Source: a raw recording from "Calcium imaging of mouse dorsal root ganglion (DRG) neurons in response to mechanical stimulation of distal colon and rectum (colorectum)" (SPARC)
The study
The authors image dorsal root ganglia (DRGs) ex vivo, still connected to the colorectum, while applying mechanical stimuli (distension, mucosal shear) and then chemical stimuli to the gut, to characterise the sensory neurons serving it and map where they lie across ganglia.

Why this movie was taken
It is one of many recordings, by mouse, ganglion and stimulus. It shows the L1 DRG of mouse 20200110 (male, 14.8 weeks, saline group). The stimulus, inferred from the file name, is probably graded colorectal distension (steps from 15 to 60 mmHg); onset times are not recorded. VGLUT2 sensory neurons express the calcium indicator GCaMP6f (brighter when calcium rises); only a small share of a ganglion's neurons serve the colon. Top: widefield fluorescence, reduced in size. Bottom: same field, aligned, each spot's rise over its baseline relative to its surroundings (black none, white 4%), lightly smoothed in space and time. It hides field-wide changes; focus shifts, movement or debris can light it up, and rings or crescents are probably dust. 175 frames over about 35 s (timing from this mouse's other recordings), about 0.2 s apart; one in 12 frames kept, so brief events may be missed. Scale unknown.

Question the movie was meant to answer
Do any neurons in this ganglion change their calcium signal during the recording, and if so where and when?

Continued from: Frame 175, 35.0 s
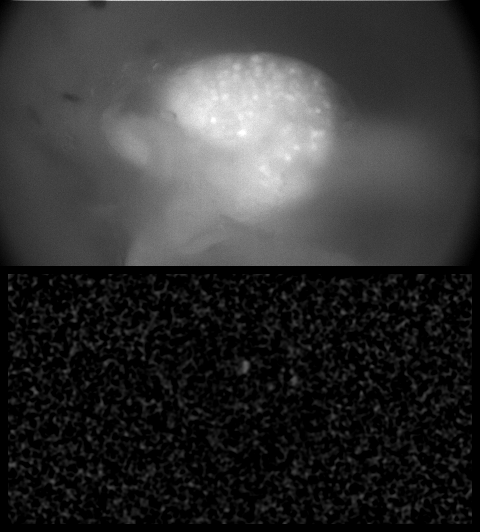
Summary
The L1 ganglion holds sensory cell bodies whose peripheral axons reach the body wall and viscera. Spikes that reach a VGLUT2 soma open calcium channels, and GCaMP6f brightens until the calcium is cleared. Most somata showed no detectable change over the 35 s. A central cell beside the brightest soma was about 5% raised at the start, declined smoothly from about 6 s and was at baseline by about 13 s. Two other cells, one peaking near 2 s and one near the upper right margin, fell silent over the first 4 to 7 s. A separate neuron between two of the brightest somata fired in repeated bursts from about 14.3 s, strongest at 20.9 and 23.3 s, with small returns near 29 and 33 s. A deeper neuron was active from 18 to about 24 s. A right-margin neuron rose near 25 s and again from 28 s, highest at 30 to 33 s and still raised at the end. A neuron or pair nearer the upper margin rose at 8 to 10 s and again from 33.4 s. The small neuron active near 14, 19, 23 and 30 s then lost about 5% of its brightness from 30.5 s, as if steady firing had stopped.

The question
Answered for where and when, not for why. About eight sites probably changed their calcium, each compact and visible in the unprocessed image too. The neuron between two of the brightest somata is the strongest case, as its bursts rise and fall while the ganglion is still. The central cell, the small neuron, the deeper neuron and the right-margin neuron are next; the upper pair and the two early cells are smaller but repeat or decay as calcium should. The movie does not show that distension caused any of this. The tissue moved out and back four times, near 4.0 to 9.1, 10.5 to 15.5, 17.1 to 22.1 and 23.5 to 28.9 s, which probably marks the steps, but no active neuron followed that rhythm. The closest match is the activity around 17 to 21 s, when the burst cell, the deeper neuron and the small neuron rose within about a second of the third shift.

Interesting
1. The tissue shifts lasted about 5 s, came every 6.5 s and were strongest the fourth time. Earlier work used four distension steps of 5 s at 15, 30, 45 and 60 mmHg [PMC6513768]. Shifts about 5 s long with the same spacing occur in another L1 and an L6 distension recording but not when this ganglion was recorded under mucosal shear. I am fairly confident that they time the stimulus. Murine colonic slow waves run faster, at 10 to 22 per minute [PMC7806270], so rhythmic contraction fits less well. Recording pressure alongside would settle it.

2. The small neuron and the deeper neuron were active in the shear recording of the same field too, while the central, right-margin and upper cells were not. They could answer both stimuli, or simply fire on their own. Confidence is moderate that they are the same cells and low on the cause. Record unstimulated baselines, anaesthetise the colonic nerve, and retrogradely label colonic afferents.

3. Most active sites lay on somata of average brightness; the very brightest cells that could be measured stayed flat, although some were saturated. Resting brightness may be a poor guide to activity, through low indicator, depth or low resting calcium. Confidence is moderate. Confocal imaging with a calcium-independent marker would test this.

